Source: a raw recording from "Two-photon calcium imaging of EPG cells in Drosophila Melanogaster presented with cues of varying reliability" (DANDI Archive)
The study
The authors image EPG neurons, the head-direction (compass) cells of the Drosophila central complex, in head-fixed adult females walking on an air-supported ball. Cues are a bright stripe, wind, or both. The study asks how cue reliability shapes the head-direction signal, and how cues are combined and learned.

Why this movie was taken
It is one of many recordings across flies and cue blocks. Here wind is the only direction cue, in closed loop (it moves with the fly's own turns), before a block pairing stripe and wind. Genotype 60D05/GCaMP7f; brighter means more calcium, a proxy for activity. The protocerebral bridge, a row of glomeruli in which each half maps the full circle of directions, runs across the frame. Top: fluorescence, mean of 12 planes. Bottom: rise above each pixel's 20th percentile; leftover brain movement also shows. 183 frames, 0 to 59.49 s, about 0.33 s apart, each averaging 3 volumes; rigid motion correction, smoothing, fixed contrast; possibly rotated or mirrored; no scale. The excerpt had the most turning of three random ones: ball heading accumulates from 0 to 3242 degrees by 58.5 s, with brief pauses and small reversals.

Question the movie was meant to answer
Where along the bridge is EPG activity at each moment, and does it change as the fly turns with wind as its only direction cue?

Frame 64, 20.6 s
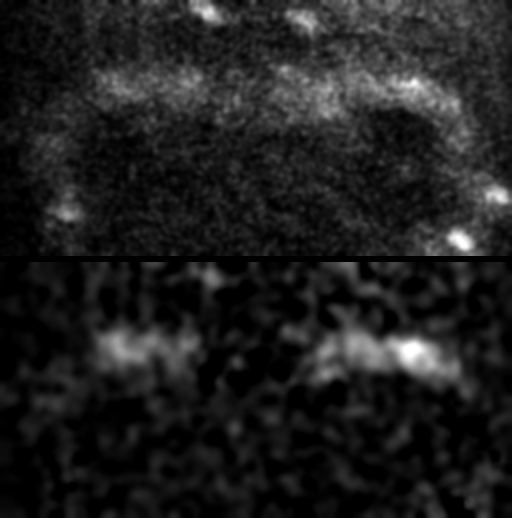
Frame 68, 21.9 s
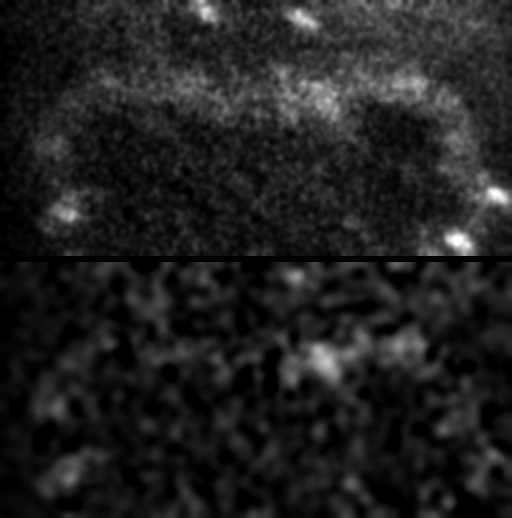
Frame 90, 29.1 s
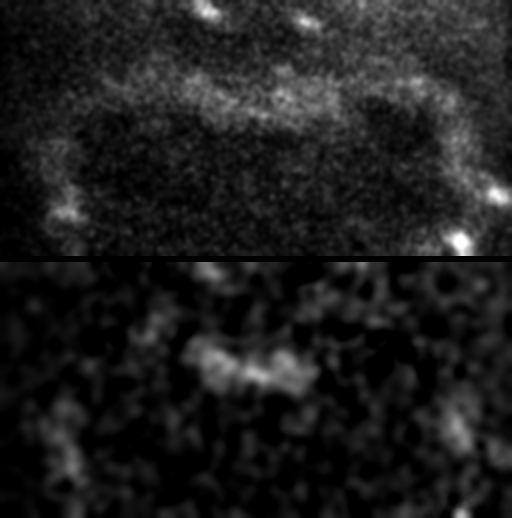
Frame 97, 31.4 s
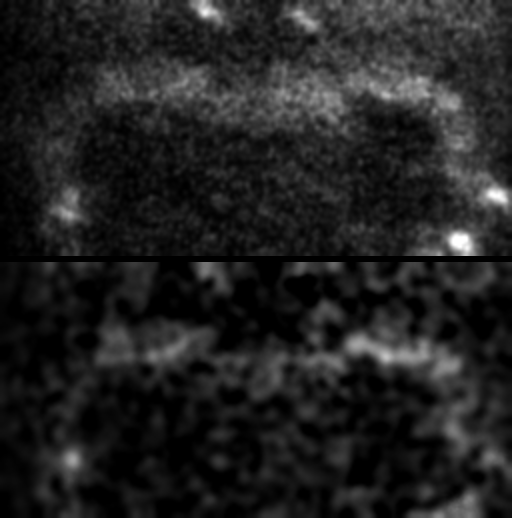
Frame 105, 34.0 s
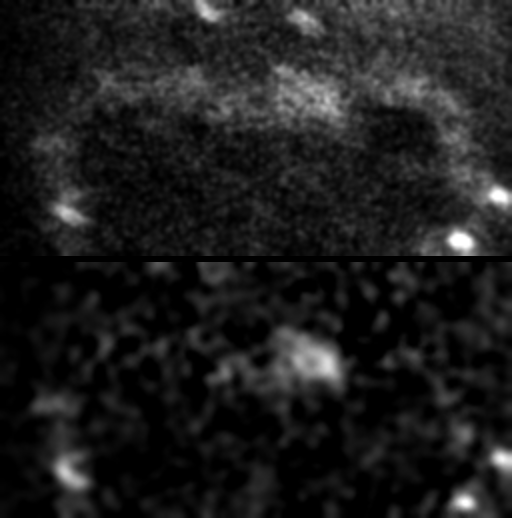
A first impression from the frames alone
The bump relocates to the seam about a second after the fly stops, possibly a delayed correction to the external direction. Seen: at 27.1 s the bump occupies mid-half and medial glomeruli; it is almost absent at 28.8 s and sits across the midline and on both arms at 29.1 s. The notes give only about 5° of ball rotation from 28.1 to 29.1 s, and list 27 to 28 s as an exception to the heading-place relation. After the move, the bump is where it also sits in the later pauses at 34 to 37 and 42 to 45 s. Inference: turning input may hold the bump off the cue-defined place, and wind may win once turning stops. The direct path from the medial end to the seam is in the tracking direction, so delayed completion of the preceding turn is a real alternative to a reset.

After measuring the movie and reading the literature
Fly compass signal shifts during a pause
In one wind-only recording the fly's compass signal moved by about a third of a circle while the ball's recorded heading changed little, but this single event cannot be shown to be a correction towards the wind.

The tests that could show a correction to the wind came out at chance or could not be run. After the four stops in this clip the bump's offset from heading changed no more than at random times (p = 0.61), and the end offsets agreed no more than chance (p = 0.52). Four stops give little power. No no-cue movie or full-rate heading was available.

The event itself is seen. Between 26.8 and 28.1 s the right medial and mid-half glomeruli of the bridge are active and the midline is silent. At 28.4 s the bump nearly vanishes, and from 29.1 s the midline and right arm are active. Both bridge halves shift. The left arm was already active. Whether the bump travelled or faded and re-formed is undecided. Within about a second it is partly back in the medial glomeruli.

Could processing have made this? Twelve planes are averaged, three volumes form a frame, and only in-plane motion was corrected. Reference spots dim slightly around the fade, so an axial shift may exaggerate it, but cannot easily brighten the midline and right arm together. Heading every 1.5 s could hide a brief turn. The excerpt was chosen for turning, which favours mismatch.

The likeliest account is a bump loosely tied to heading in this one clip. In slow moments offset strength is 0.16, against 0.92 for the same fly with a stripe and 0.79 for another fly with wind. Mismatches above 90 degrees fill 33 of 103 one-second pairs, against 6/131, 2/131 and 0/179 in three other movies. Several measurements go against this. A fourth movie gives 22/101, though its phase is unreliable. Faster turning inflates mismatch here, and I ran no rate-matched control. At 54-58 s the bump moves steadily in the expected direction. Three of four stops end within 42 degrees of each other; the fourth is 139-181 degrees away.

Of six stops aligned in two other movies, five show no relocation in the pause and one is ambiguous at low signal; in one of the five the offset shifts just before the stop. Delayed completion of the turn remains possible: the same fly with a stripe also catches up late after a fast turn.

The nearest paper I opened is the source, PMC12321575: flies differ in how accurately each cue is encoded, and the bump drifts without airflow, with immobile moments excluded from accuracy. Shifts of the fly compass in darkness are also known (PMC5440168). What is left is one example whose cause is untested.

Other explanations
1. Delayed completion of the preceding 190 deg turn plus indicator lag (about 17%). For: the short route is in the tracking direction; the same fly's stripe clip also catches up late, about 40-42 s. Against: the bump holds for 1.3 s (frames 83-87) before moving and then fades instead of gliding; after the 10.5 s stop it moves in the non-tracking direction.

2. Ball movement between heading samples (about 10%). For: 1.5 s sampling; the bump is partly back by 30.1 s. Against: it needs a large excursion within 1.5 s; the reader's notes, which I do not have, gave about 5 deg.

3. Reset to a wind-defined direction (about 7%). For: 3 of 4 stops end within 42 deg. Against: 1 of 4 ends 139-181 deg away; both stop tests at chance.

4. Brain movement or focus (about 6%). For: reference-spot peaks dip at frames 87-88 and 88-94; only in-plane motion was corrected. Against: both bridge halves shift by a similar phase, and new regions brighten by 6-9 SD. It could exaggerate the one-frame fade more easily than cause the move.

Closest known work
PMC12321575 (opened): nearest; same data and cells. Same: some flies encode heading less accurately with one cue; drift without air. Differs: no stop-aligned analysis found.

PMC5440168 (opened, selected passages): E-PG bump in darkness with drift and larger low-frequency shifts from heading. Differs: no wind and no stop-triggered jump in those passages.

PMC9770022 (opened, selected passages): rat head-direction cells lose tuning in fast dark rotation and recover afterwards with random offsets. Differs: rat, passive rotation.

PMC9729112 (opened, selected passages): slow EPG drift and abrupt shifts with dopamine manipulation. Differs: no stop analysis seen.

PMC10060160 (not opened, search abstract only): mouse head-direction drift and reorientation.

Left as new: only one unexplained example of a relocation in a recorded pause under wind.

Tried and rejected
Fixed-period Fourier phase, principal-component phase and separate halves all show the move. Varying lag and gain did not rescue tracking (best 0.35 with the right sign by Fourier phase, 0.39 with the wrong sign). Frame 88 as a blend: rejected. Route of the bump: undecided, because phase in frame 88 has near-zero amplitude. Fly 42's flagged relocations: reported but not trusted. Searches for stop-triggered re-anchoring found nothing closer.

